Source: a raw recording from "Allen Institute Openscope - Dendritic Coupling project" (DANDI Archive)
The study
Awake head-fixed mice, free to run on a wheel, watch Gabor-patch sequences and natural movies to which they were habituated and whose patterns are violated in later sessions. The collection was made to ask whether coupling between apical dendrites and cell bodies depends on how well visual input matches predictions.

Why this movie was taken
It is one recording of many, not chosen for what it shows. Male mouse, 161 days old (Rbp4-Cre;Camk2a-tTA;Ai93), primary visual cortex, GCaMP6f in layer 5 pyramidal neurons (brighter when calcium rises with activity). Two planes were imaged together by two-photon: left, nominal depth 16 µm, aimed at apical dendrites; right, 286 µm, aimed at cell bodies. A bright cell may ghost at the same spot in the other panel. The clip covers 0 to 50.11 s in 160 frames, each averaging 3 raw frames taken at 9.5 Hz, so brief events are blurred. Motion-corrected and denoised by the authors; fixed contrast set separately per panel; scale not recorded. Gabor sequences ('fixed' block; four 0.3 s images, then 0.3 s blank, every 1.5 s) run throughout; pattern-violating sequences at 7.8–10.5 and 34.9–39.1 s. Mean running speed is 0 cm/s throughout.

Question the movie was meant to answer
How does activity in the dendritic and somatic planes behave during regular and pattern-violating sequences, and is it related between planes?

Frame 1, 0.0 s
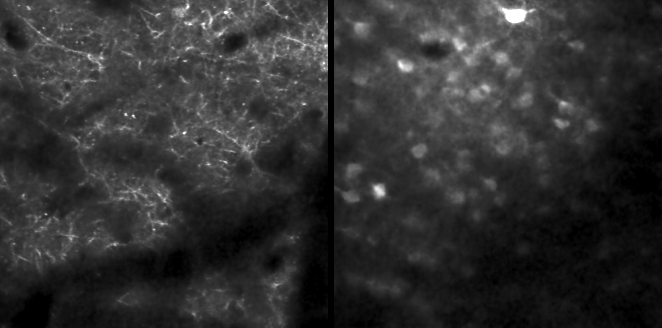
Layer 5 pyramidal neurons of visual cortex span the two planes: their cell bodies lie in the deeper one, and their apical dendrites climb to branch as tufts just beneath the brain surface. In general, basal dendrites near the soma receive much of the feedforward and local input, while tufts receive long-range feedback. Somatic spikes can propagate up the trunk, and tuft input can trigger dendritic calcium spikes that promote bursts. The experiment asks whether this exchange changes when a familiar Gabor sequence is broken.

GCaMP6f reveals fine, branching dendrites with small bright spots, probably varicosities, spines or branches seen end-on. Below, rounded somata sit in a haze of out-of-focus neuropil. Dark, branch-free bands and holes in the upper plane are probably surface vessels; blood absorbs and scatters light, which may partly explain why the tissue beneath them is dim.

The mouse is still and regular sequences are running. Most somata are dim and a few are bright, including one intense cell with processes extending from its body. These may be active, but strong expression or chronically high calcium would look the same in one frame. Linking a tuft to its own soma is also impossible here, because the connecting trunks lie between the planes.

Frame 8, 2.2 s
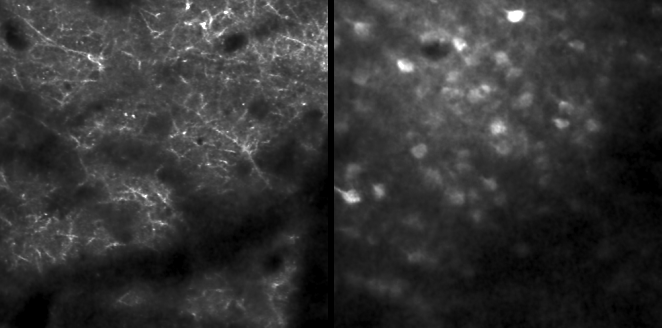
Individual layer 5 neurons are starting and ending calcium transients at different times, on top of a weaker brightening that much of the population shares. A bright cell loses about half of its extra signal within a second, as expected when GCaMP6f clears after a burst. The intense soma fades more slowly and is still the brightest cell at 2.2 s, so it probably fired for longer. This settles part of the earlier doubt: their brightness was at least partly activity. As they fade, a neighbour of the first cell, at the field edge, rises from 1.9 s together with its attached process. A mid-field soma brightens weakly from 0.6 s and strongly at 2.2 s, roughly one sequence period apart, but two events cannot show locking to the Gabors.

At 2.2 s the diffuse neuropil signal rises in both planes at once, and several somata brighten with it, which points to input shared across the network. In the tuft plane, short stretches of several branches brighten most, through back-propagating spikes or local dendritic calcium entry. This timing does not establish that these branches and somata belong to the same neurons. The faint rounded patch in the tuft plane that dims with the intense soma lies at its matching position, so it is probably its ghost.

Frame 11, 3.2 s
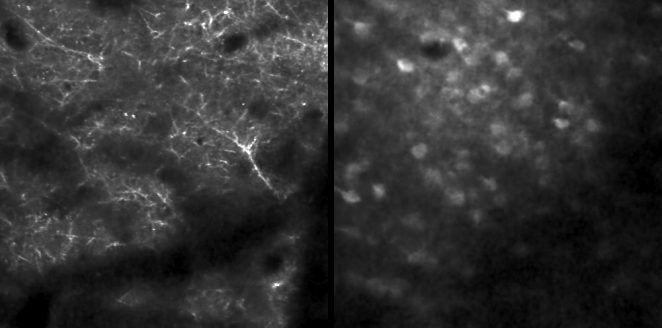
One apical tuft now has a large calcium transient. Between 2.8 and 3.2 s, its branch point, the thick process entering it and the bases of several daughter branches brighten together, while neighbouring arbors barely change. Such joint recruitment suggests a regenerative event, either a dendritic calcium spike or a somatic burst propagating upward, rather than input to a few isolated synapses. With about 0.3 s per frame, its origin and direction of spread cannot be read. A short dendritic segment further off also brightens at 3.2 s.

No soma visibly rises with this tuft. That does not show the dendrite acted alone, since its cell body may lie outside the field or at another depth.

The earlier activity is ending in both planes: the soma that peaked at 2.2 s falls mostly between 2.5 and 2.8 s, the cell with the attached process dims, and a cluster of bright upper branches fades. The overlap fits coupling but does not pair any tuft with a soma. Only regular sequences have run so far, so violation is not needed for large tuft events.

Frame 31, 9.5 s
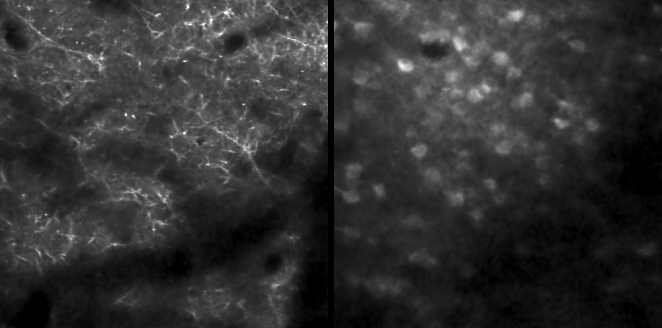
Activity in both planes keeps passing between single neurons or branches, while weaker shared rises recur, and up to 9.5 s the first pattern-violating sequences bring no population surge. The large tuft event has collapsed by 4.1 s, with trunk and branches fading together, as expected after one brief calcium influx. The brightest soma at 3.2 s holds its level to 4.1 s and has dimmed by 5.4 s, perhaps because it fired for longer. The mid-field soma fires a third time at 3.8 s. Its onsets at 0.6, 2.2 and 3.8 s are spaced by about one sequence, which suggests that the Gabors drive it.

The neuropil of both planes brightens together near 4.1 and 6.6 s, the second time with two somata on either side of the deeper vessel. Such rises fit a common visual or arousal-related input. Between them, from 5.0 to 5.4 s, a short dendritic segment flares while one soma brightens; by 6.3 s both have largely faded. They lie at different lateral positions, so neither is the other's ghost. One neuron could produce both, but so could two that happened to be active together.

A soma beside the formerly brightest one rises at 7.9 s, just as the violations begin, peaks near 8.2 s and is gone by 9.5 s. One such cell cannot be attributed to surprise, since similar transients occurred during regular sequences.

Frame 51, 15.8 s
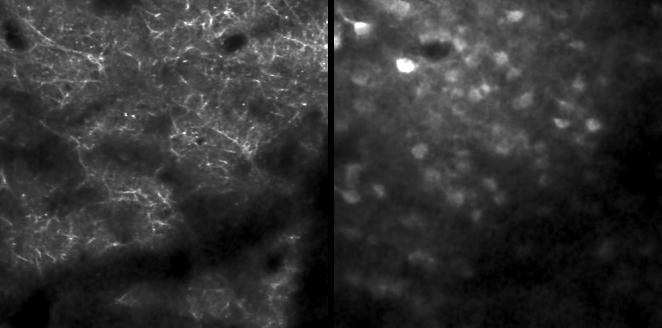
The apical tuft that fired at 3.2 s is recruited again around the end of the violations, so the same dendrites respond in both contexts. At 9.8 s, half a second into the second violating sequence, its longest daughter branch brightens. At the same moment a long dendrite in another arbor and several somata brighten, as does the neuropil of both planes. This shared rise is no larger in the somatic plane than those at 2.2 and 4.1 s, so it need not reflect surprise. The whole tuft then peaks at 10.7 s, stem, fork and daughters together, just after regular sequences resume, and has largely faded by 11.7 s. A separate segment across the vessel brightens with it now as at 3.2 s, so it probably belongs to the same arbor. A dendritic spike or a back-propagating burst could recruit them this way.

Near 14 s one thick daughter brightens strongly while the stem stays dim, so calcium entry can also be confined to part of this tuft.

A dendrite beside the tuft brightens weakly at 9.8 s and strongly at 11.3–11.7 s, and one distant soma rises both times. That repeat makes them a candidate pair, though shared input remains possible. Other segments flare at 12.6 s and a soma at 15.1 s.

At 15.8 s one vessel-side soma becomes intensely bright alongside a neighbour with an attached process, probably through strong spiking. No comparable tuft event accompanies them, but their tufts may lie outside the field or plane.

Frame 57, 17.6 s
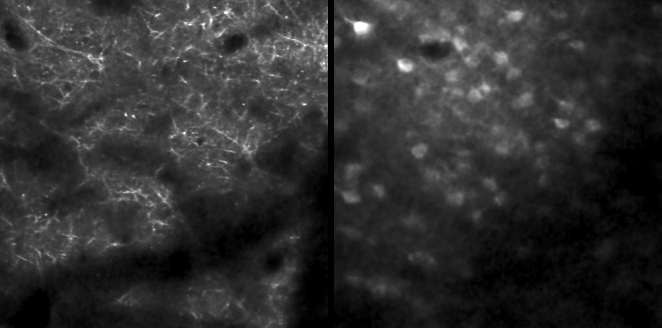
Two neighbouring layer 5 neurons started firing together and now stop at different times while regular sequences run. Both rose between 15.4 and 15.8 s, within one frame of each other. The vessel-side soma stays near its peak until 16.1 s and has almost returned to its resting level by 17.6 s. The cell with the attached process brightens further, its process included, and stays at or near the display limit throughout. GCaMP6f would have dimmed visibly had spiking stopped, so this cell probably keeps firing. A shared input could have started both bursts, with each cell's own drive or excitability setting how long they last, but chance overlap is not excluded. As the vessel-side soma fades, a dimmer part shows inside it, probably the nucleus, from which GCaMP6f is usually excluded.

A distant soma flashes weakly at 16.1 s and is gone within about a second, consistent with fewer spikes.

In the tuft plane, some branches brighten modestly around 16.1–17.0 s and then weaken, but no trunk and its daughters light up together. Strong somatic activity thus occurs without a large event in the visible tufts, though these cells' own tufts remain unidentified, so uncoupling is not shown.

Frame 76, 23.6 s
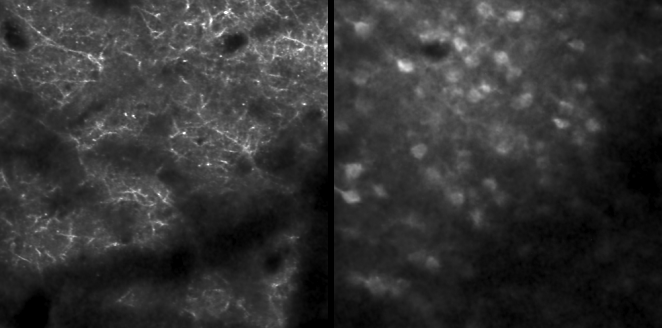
The strongly firing pair now falls quiet, at different times, and activity moves to other layer 5 neurons while regular sequences continue. The vessel-side cell has returned to rest by 18.0 s and brightens again briefly at 18.6 s, so it fires anew. The process-bearing cell is still bright at 18.6 s and then fades until about 21 s, as expected when spiking wanes and calcium clears. The vessel-side cell afterwards holds a moderate, steady level, perhaps through high expression or ongoing weak firing.

A soma on the other side of the vessel fires near 18.6, 20 and 21.7 s. Those intervals are close to one sequence period, which suggests that the Gabors drive it. Further brief transients appear in scattered somata: one at 18.9 s, the edge soma with its process at 21.7 s alongside a patch beside the vessel-side cell, and two more by 22.7 s. By 23.6 s a neighbour of the edge soma has brightened.

In the tuft plane, a few connected branches flare at 21.7 s and are back to baseline at 22.7 s, probably local dendritic calcium entry or back-propagating spikes. Somata rise at the same moment, but one coincidence cannot pair them.

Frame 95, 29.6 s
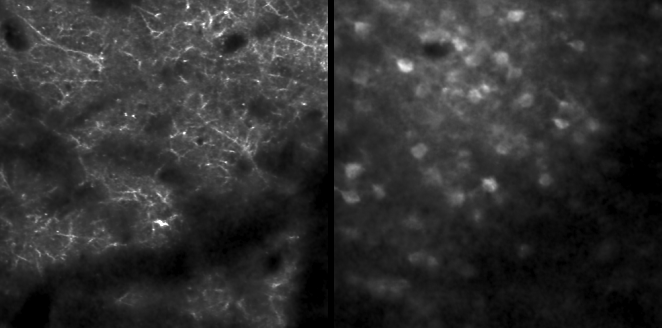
The broadest shared brightening so far opens this interval, during regular sequences, so neither plane needs a violation to become widely active. From 23.6 to 24.9 s the neuropil of both planes rises together and several somata brighten at 23.9 s, while two neighbouring segments of one tuft arbor flare. A common input, visual or linked to arousal, would explain this better than independent firing. The patch beside the vessel-side cell then flares strongly at 24.9 s and more weakly near 26.5 s; it may be another neuron or a proximal dendrite.

Activity then becomes local. Around 25.5 s several short, thick branch segments beside an upper-plane vessel flare as a soma in a distant cluster lights up, and all are near baseline by 26.5 s. At 29.6 s a single segment in another arbor flares, but the soma bright at that moment had already peaked 0.3 s earlier. Neither pair shares a lateral position, so these are not ghosts. A somatic burst could precede its dendritic signal, but chance or shared input still fits.

Other somata rise without an obvious tuft event: one appears at 27.7 s, peaks at 28.0 s and has faded by 29.6 s, and another peaks near 29.0 s. The edge soma with its process is bright at 26.5–27.7 s while its neighbour is dim, then fades as that neighbour recovers, suggesting independent firing.

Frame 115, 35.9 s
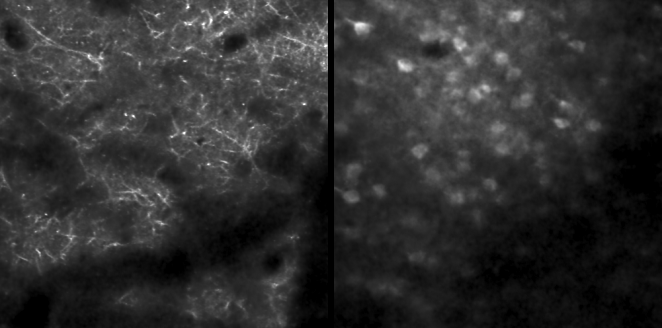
The dendritic flare and the soma that preceded it both subside by 30.6 s. Their similar brief course fits one neuron's burst or two short coincident events, and still does not pair them.

Layer 5 firing then stays scattered as regular sequences give way to the second violating block. The process-bearing cell of the pair active at 16 s fires repeated bursts, at 31.5, 33.1 and 35.3–35.6 s, and is dimmer in between. The intervals of about 1.6 and 2.2 s do not hold to the sequence period. Since its first two bursts precede the violations, the third cannot be attributed to surprise. A spot beside it flares at 33.7 s, perhaps another soma or a process.

The distant soma that rose with a tuft segment at 9.8 and 11.3 s flashes again at 32.5 s, and that same segment brightens at 32.1–32.5 s. Recurrence after 20 s of quiet makes this the best candidate for a dendrite and soma of one neuron, though both could instead follow a common input.

Once violations begin, a soma across the vessel from the vessel-side cell brightens at 35.0–35.3 s and the mid-field soma at 35.3–35.6 s, but the population does not surge. Single tuft segments flare at 34.3 and 35.3 s, and no trunk lights up with its daughters, so these somatic events have no obvious large dendritic counterpart.

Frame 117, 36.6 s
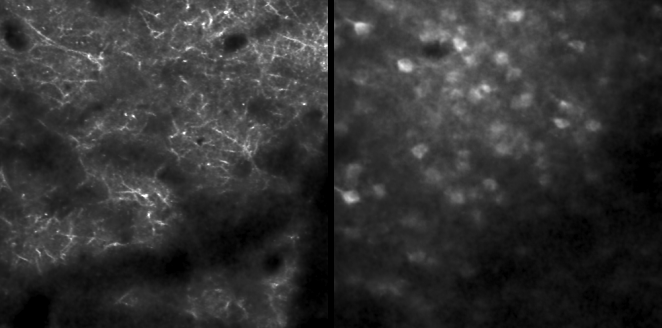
A dendritic event and a somatic burst begin together during the pattern-violating block, within a general rise in activity. Both are weak or absent at 36.2 s and clear at 36.6 s, so their onsets match to within about one 0.3 s frame. In the tuft plane, several segments in one branch cluster brighten at two separated sites, far more than the arbors around them. In the deeper plane, the edge soma with a process that fired at 26.5 s, distinct from the repeatedly bursting cell, brightens along with that process. The same soma and cluster also brightened together at 2.2 s, but the soma has fired several times since without the cluster.

The two lie at different lateral positions, which excludes a ghost. One neuron's burst propagating into its tuft, or a dendritic spike driving that burst, would fit, but so would shared input or chance, and the order is unresolved.

Meanwhile the repeatedly bursting cell dims, as does the mid-field soma, probably as calcium clears after their spikes. From a low point at 35.9 s the neuropil of both planes brightens by 36.6 s. Rises of this size also occurred during regular sequences, so this one is not evidence of a response to surprise.

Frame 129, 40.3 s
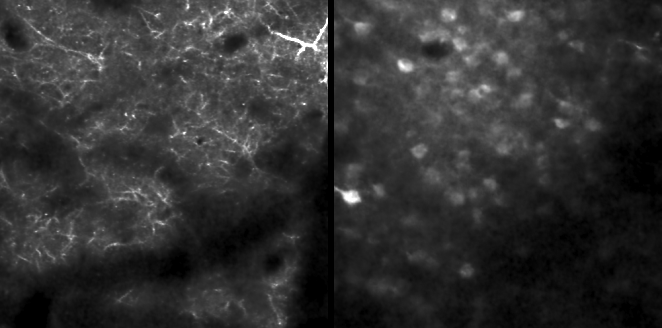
One tuft now produces the largest dendritic event so far, after regular sequences have resumed. Between 39.7 and 40.3 s its thick stem, fork and several daughters become intensely bright together, probably through a dendritic calcium spike or a burst propagating upward. Faint threads at the matching position in the deeper plane are probably its ghost.

The edge soma from 36.6 s fires again within the same interval, more strongly. The two lie on opposite sides of the field, and layer 5 trunks usually rise nearly vertically, so one neuron seems unlikely. The branch cluster that brightened with this soma at 36.6 s stays at baseline, which weakens that pairing; variable dendritic propagation could still explain it.

During the violations, the vessel-side cell of the earlier pair starts to brighten at 36.9 s, fires strongly at 37.2–37.5 s and decays over about three seconds, exposing its dim, probably nuclear, interior. Only short segments of one arbor flare at that time, so no visible tuft shows a comparable event. The repeatedly bursting cell peaks again at 37.8 s, and another soma flashes at 39.7 s.

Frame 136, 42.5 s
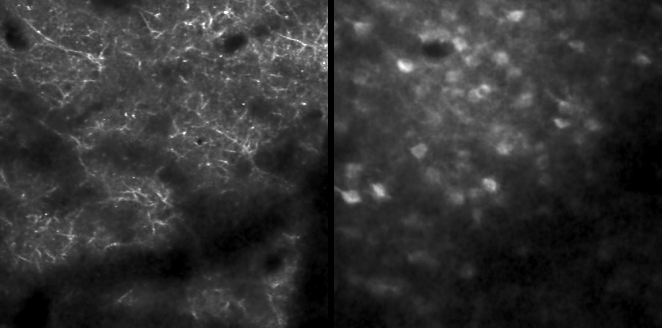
The large tuft event ends while layer 5 firing moves to other cells. Calcium falls together in the stem, fork and daughters, mostly between 40.7 and 41.6 s, leaving a thin branch visible at 42.5 s. This fits clearance after one strong influx. The matching faint threads in the deeper plane vanish too, supporting the ghost reading. The edge soma has already dropped by 40.7 s, while the tuft is still intense, and it fires again at 41.6 s as the tuft keeps fading. This separation argues against pairing them, though display saturation could hide the tuft's early decline.

At 42.2 s a soma appears almost beneath that tuft, after the ghost has gone, so it is probably a real cell. Its brief, late rise, without renewed tuft activity, gives no sign that it drove the event. By 42.5 s the edge soma's neighbour, the cell that was bright at the very start, and another soma about a third of the field away brighten within the same frame interval, through shared input or coincidence. Visible tufts show only small, brief local flares, as at 41.0 s.

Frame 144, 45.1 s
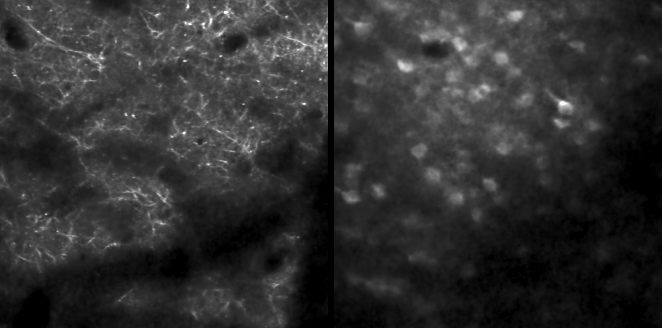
Layer 5 firing passes from one set of neurons to another while regular sequences run. The edge soma's neighbour and the other soma that brightened with it both fade mostly between 42.9 and 43.5 s, consistent with short bursts. The patch beside the vessel-side cell flares at 42.9 s and is nearly gone by 43.5 s while that cell stays bright, slightly favouring a separate neuron, though a dendrite remains possible.

Between 44.1 and 44.8 s a further soma with an attached process becomes intensely bright, its process included. It lies on the far side of the field from the edge soma and from the repeatedly bursting cell, and has been quiet until now. Strong spiking spreading into a proximal dendrite would explain this. A distant soma also peaks at 44.8 s, but has weakened by 45.1 s while the intense cell stays bright, so it probably fired less.

The visible tufts show no clear accompanying event. As the bursting cell's own tuft is unidentified, this neither shows nor excludes coupling.

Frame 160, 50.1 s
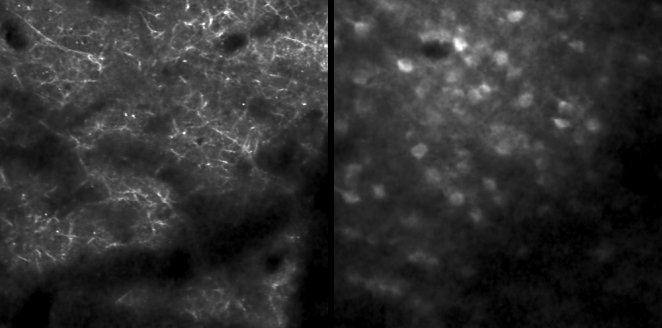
A layer 5 neuron that had been quiet until 44.4 s fires a second burst here, and activity then passes to other cells during regular sequences. Its soma and process lose most of their extra signal by 45.7 s, brighten again at 46.0–46.3 s, about one sequence period after the first burst, and then dim, mostly by 47.6 s. The edge soma with a process fires at 45.4–45.7 s, as this cell is dim.

In the tuft plane, a short dendritic segment flares at 46.6 s and is gone by 47.6 s, without an obvious somatic onset. A long dendrite flares at 47.3 s, and by 48.5 s the branch point at its end brightens, as does one soma beside the deeper vessel. The soma lies laterally near that branch point, making it a plausible but unproven partner. It decays to rest by 49.8 s and fires again at 50.1 s, while the dendrite stays quiet.

Across the recording, single-cell and single-branch events ride on a weak neuropil rhythm at the 1.5 s sequence period, present in both planes and peaking about half a second after each sequence begins. Two somata, mid-field and beside the vessel, also tend to start their transients at that phase. The Gabors therefore reach this network, but no surge sets the violations apart. Events coincide between planes more often than chance allows, yet none proves coupling within one neuron.

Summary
Layer 5 pyramidal neurons collect much of their feedforward and local input near the soma and long-range feedback in apical tufts. From other work, somatic bursts can invade the tuft, and dendritic calcium spikes can promote bursts. Here, in a still mouse, GCaMP6f shows brief events in single cells and branches riding on weaker rises shared by both planes.

One tuft is recruited as a whole, stem and daughters together, at 3.2 s and again at 10.7 s, after one daughter led at 9.8 s; near 14 s a daughter brightens with the stem dim. A second tuft gives the largest event at 40.3 s. Regenerative dendritic spikes or propagated bursts probably cause these. More often, short segments flare and fade within about a second (5.4, 11.3, 12.6, 29.6 s). Somata show brief transients and longer episodes: a pair that starts together at 15.8 s, one cell staying intense until about 19 s; that same cell bursting again from 31.5 to 37.8 s; another firing two bursts at 44.8 and 46.3 s. Shared rises occur at 2.2, 4.1, 6.6, 9.8 and, most broadly, 23.9–24.9 s. By 50.1 s no large dendritic event remains.

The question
Partly answered. The neuropil of both planes follows the 1.5 s sequence, peaking about half a second after it begins. A clip of this mouse watching natural movies lacks that rhythm, so it probably is visual drive. Mean brightness during violations does not differ from other times in either plane. The rise at 9.8 s falls within violations, but similar ones occur during regular sequences. The same tuft fires in regular sequences (3.2 s) and around the end of violations (10.7 s), so violation is not required. Two short blocks cannot exclude a small effect; in a related dataset, sensitivity to violations grew over days in distal dendrites and fell in somata (PMC10860604).

The planes are related as a population: their diffuse signals rise and fall together, and onsets of selected dendrites and somata coincide about one and a half times as often as when one plane is shifted in time. Coupling within a neuron is unresolved. One segment and a distant soma share all three of their onsets (9.8, 11.0, 32.1 s), the best candidate pair. The edge soma and its cluster match at 2.2 and 36.6 s, but that soma often fires without it. Strong somatic firing also occurs without a visible tuft event (15.8, 44.8 s). Connecting trunks are unseen and onsets are coarse.

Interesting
1. One tuft shows calcium at two scales: whole (3.2, 10.7 s) and one daughter without the stem (14 s). Local NMDA spikes and tuft-wide calcium spikes could explain this. In V1, tuft-wide events dominate and branch-specific ones are rare and small (PMC6974354). I am confident of the difference in extent, but not of mechanism, since branches leave the plane. Fast volumetric imaging of sparsely labelled cells, with NMDA-receptor or calcium-channel block, would test it.

2. Two somata, mid-field and beside the vessel, tend to begin their transients at one phase of the sequence, while other active cells do not. Visual drive onto tuned cells could explain this. My confidence is moderate, as there are only six to twelve onsets per cell, chosen after seeing them. Trial-aligned traces over the whole session, with sequence timing jittered, would test it.

3. Some somata flash for under a second, while others stay bright for seconds (16–19 s). Different layer 5 subtypes, sustained input or different indicator levels could cause this. I am confident of the durations but unsure of the cause. Retrograde labelling of projection targets and cell-attached recording during imaging would separate these.

